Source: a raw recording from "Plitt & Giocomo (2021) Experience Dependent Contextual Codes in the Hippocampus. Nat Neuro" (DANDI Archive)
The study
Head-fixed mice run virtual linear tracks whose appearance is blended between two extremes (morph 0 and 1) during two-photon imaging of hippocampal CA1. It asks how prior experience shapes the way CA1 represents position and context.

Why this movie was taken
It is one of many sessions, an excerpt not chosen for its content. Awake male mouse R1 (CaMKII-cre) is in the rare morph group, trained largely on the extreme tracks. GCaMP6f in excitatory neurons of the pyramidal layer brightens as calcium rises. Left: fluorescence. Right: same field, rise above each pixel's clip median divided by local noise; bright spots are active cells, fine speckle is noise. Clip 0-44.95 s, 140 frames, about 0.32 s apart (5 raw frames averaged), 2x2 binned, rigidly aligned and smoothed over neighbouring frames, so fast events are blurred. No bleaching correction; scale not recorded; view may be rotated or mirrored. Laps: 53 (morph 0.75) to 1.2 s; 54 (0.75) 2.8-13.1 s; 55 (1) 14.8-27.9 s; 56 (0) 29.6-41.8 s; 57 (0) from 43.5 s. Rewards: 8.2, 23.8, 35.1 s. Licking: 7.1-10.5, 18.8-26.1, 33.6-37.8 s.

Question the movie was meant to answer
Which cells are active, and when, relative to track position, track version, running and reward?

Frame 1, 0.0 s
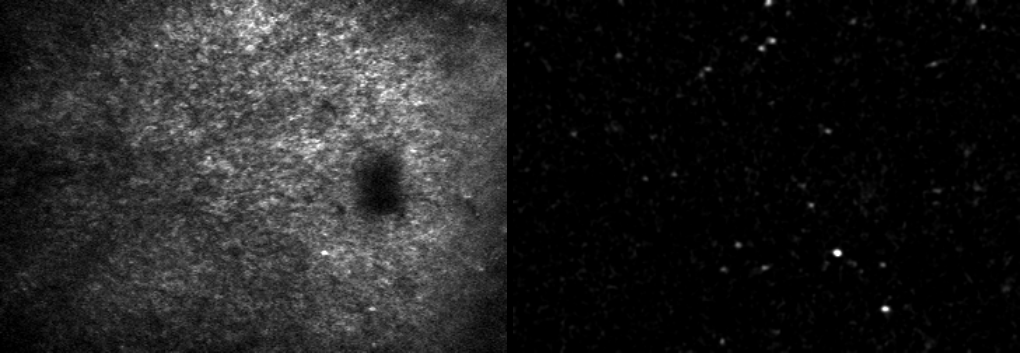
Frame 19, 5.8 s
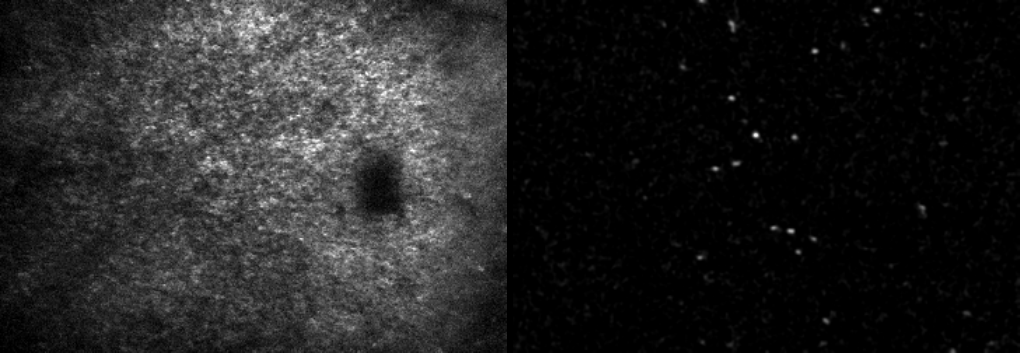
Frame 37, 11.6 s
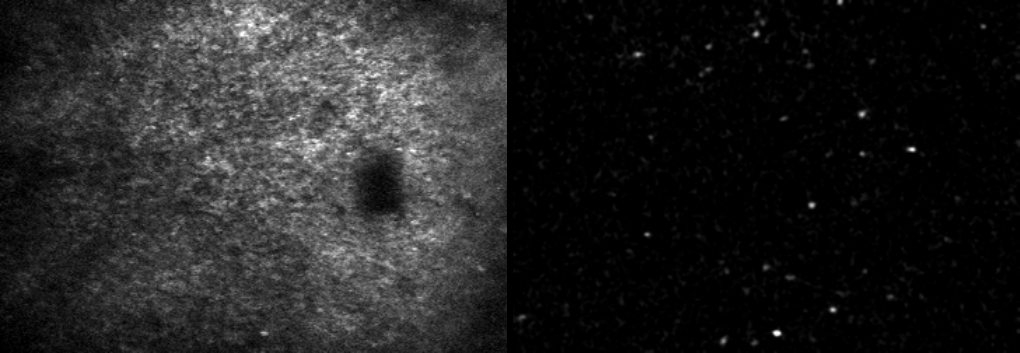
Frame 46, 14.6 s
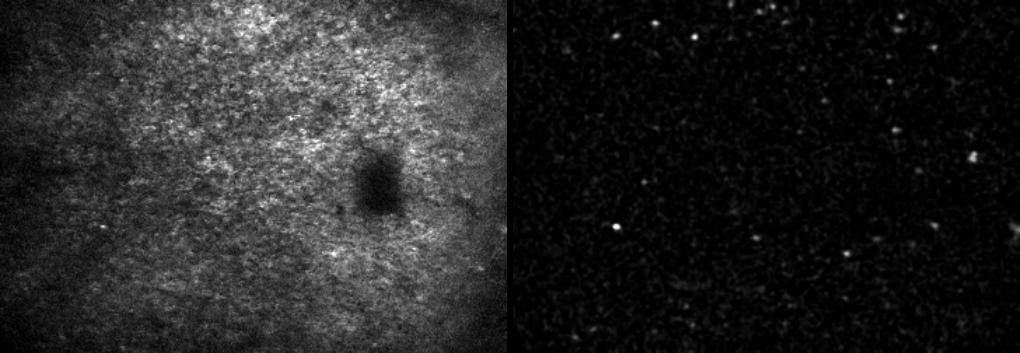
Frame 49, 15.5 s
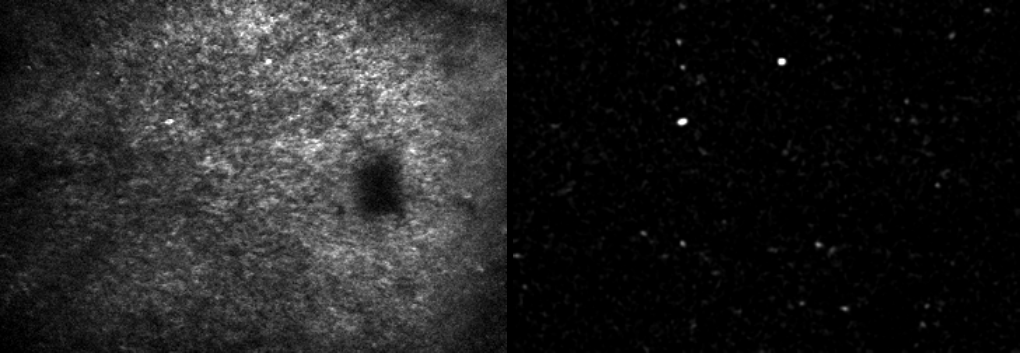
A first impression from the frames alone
CA1 replays an ordered sequence between laps that begins according to the lap just finished and ends in a shared pattern. Frames: the two gaps that follow morph 0.75 laps match closely. A far cell and a cell above the dark gap lit at 2.3 s return at the same spots at 14.6 s and again at 29.4-29.8 s. The third gap, after morph 1, matches less, and the fourth, after morph 0, starts with mostly different cells and resembles the others mainly near its end. One cell lit at 28.1 s returns at 42.4 s, so the fourth gap is not wholly new. Inference: the early gap may still carry the previous track's map, and the network may then converge on a common 'about to start' state. That would be a between-trial memory trace as well as a time or distance code. With four gaps, elapsed time, running and the visual reset are confounded.

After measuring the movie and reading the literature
Between laps, CA1 activity depends on surrounding tracks
In the roughly two seconds between virtual laps, mouse hippocampal cells fire in a repeatable order, and at first the active cells are more alike after similar tracks than after different ones, although whether this is memory of the old track or something visible in the gap is untested.

One test limits this finding. To show that CA1 remembers the finished track rather than anticipating the next, gaps must differ in one and not the other. In the main movie only the third gap does so (after morph 1, before morph 0). It resembles the prior-matched gaps more than the next-matched one just after lap end, but not significantly (0.28, interval -0.04 to 0.56), and the difference is gone by 0.6-0.9 s.

What is seen is otherwise solid. CA1 cells fire in a repeatable order in all four gaps; cells shared by two gaps keep their order in 6 of 6 pairs. Diagonal bands appear in the display panel and in an independent treatment of the raw panel. Early in the gap, those after morph 0.75, 0.75 and 1 share cells (0.71, 0.43, 0.38); the only gap after morph 0 does not (-0.02, 0.03, 0.12). The shared cells are few, 4-6 per similar pair against under one expected.

Across five movies from four mice, gaps after similar tracks were more alike in 5 of 5 at 0.3 s, but 4 of 5 once cells active before lap end were dropped, 3 of 5 at 0.6 s and 2 of 5 at 0.9 s. The pooled effect holds at all three times (p = 0.002, 0.005, 0.012) and without any one movie at 0.3 s (p at most 0.019 in all cells or quiet cells). It weakens when morph 0.5 is grouped with 0. The coming track is unrelated at 0.3 s (p = 0.12) but equally informative later. F5 adds almost nothing, and prior and next are confounded in rec_15970528.

Could processing have made it? Five-frame averaging and smoothing can leak lap-end firing into the first window, but the pooled effect survives at 0.6 s in cells quiet before lap end (p = 0.016). Median subtraction treats all gaps alike. The excerpt, however, leaves 3-4 gaps per movie and one after morph 0 here. Drift predicts less similarity with time; none was seen.

The first reader's 'shared ending' is clear only in R3, partial in R1 and one R4 movie, and absent in two. 'Replay' is the wrong term: the mouse is running.

The cause is untested. The simplest reading is that the old map continues briefly before the next takes over. A visual difference in the gap is the main rival; the source paper could not be opened. The nearest opened paper, Sun and colleagues, reports dark-gap activity linking trials, and track ends alike across trial types. What may be new is early dependence on the previous blended track. Decoding all gaps of the session with the display log would settle it.

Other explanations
1. Visual difference in the gap (curtain, background, delayed screen change). About 20%. Not testable: no display log, source Methods unreadable. Against: a later task of the same laboratory used a black curtain then a uniform gray zone (PMC12229899), but that is another task.
2. Next-track information or visibility. About 10% as the main cause. Prior and next are fully confounded in rec_15970528, and the main movie's separation is not significant. It probably contributes from 0.6 s on.
3. Calcium decay and smoothing from the lap's last fields. About 5% as sole cause. Averaging plus 1-2-1 smoothing can leak lap-end firing into the 0.3 s window; the pooled effect persists at 0.6 s and in pre-quiet cells, and in main gaps 2 and 3 match (0.38) though the laps' last seconds do not (-0.03).
4. Drift. About 3%. In four of five movies the odd gap is also the last. Against: similarity did not fall with separation (+0.15 per 20 s after accounting for prior and next), and rec_15970528 matches first with third gap.
5. Speed, time or distance. In main, gaps 1 and 4 have similar speed (71-79 cm/s over 2 s bins) and length (1.6-1.7 s) yet do not match early. Not matched in detail elsewhere. They can explain the order itself.
6. Reward history. Distance from reward predicts the wrong pairs in main (gap 2 after 298 cm and gap 4 after 280 cm differ; gap 2 and gap 3 after 371 cm match); other outcome history untested.

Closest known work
PMC11964937 (Sun et al. 2025), passages opened: nearest. Same: CA1 imaging, two alternating VR trial types, a 2 s dark teleport whose activity links one trial to the next, splitter cells. Differs: it reports high correlation between trial types at track start and end in trained mice; the passages give no prior-trial analysis inside the dark period.

PMC12229899 (Sosa, Plitt & Giocomo 2025), passages opened. Same: same laboratory, CA1, teleport gap; reward-relative sequences extend sparsely into it. Differs: anchored to reward; no previous-environment coding in the gap in what I read.

PMC8893323 (source): tried, not available.

PMC5575492 (model of flickering between maps after a cue switch), abstract only. Same: old map reappears after a switch. Differs: theta-scale flicker, model.

Left as possibly new: early similarity of gaps by the previous blended track in a task with no stated need to remember it. Retrospective and splitter coding is established knowledge.

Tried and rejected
Rejected: universal shared ending (clear in 1 of 5 movies); calcium carry-over as sole cause; misalignment; brightness change and repeated frames; drift as sole cause; reward-distance code in main.

Came out against my reading: prior-minus-next contrast in main not significant at any offset; rec_15970523 reverses in pre-quiet cells; strict count falls from 5 of 5 to 3 of 5 at 0.6 s and 2 of 5 at 0.9 s; the next-track effect is as large by 0.6-0.9 s; p = 0.058 at 0.6 s with the other morph boundary in pre-quiet cells (all). F5's interval includes zero; rec_15970523 order is weak (rho 0.06-0.60).

Not possible here: gap visuals, whole-session decoding, second session of R1.

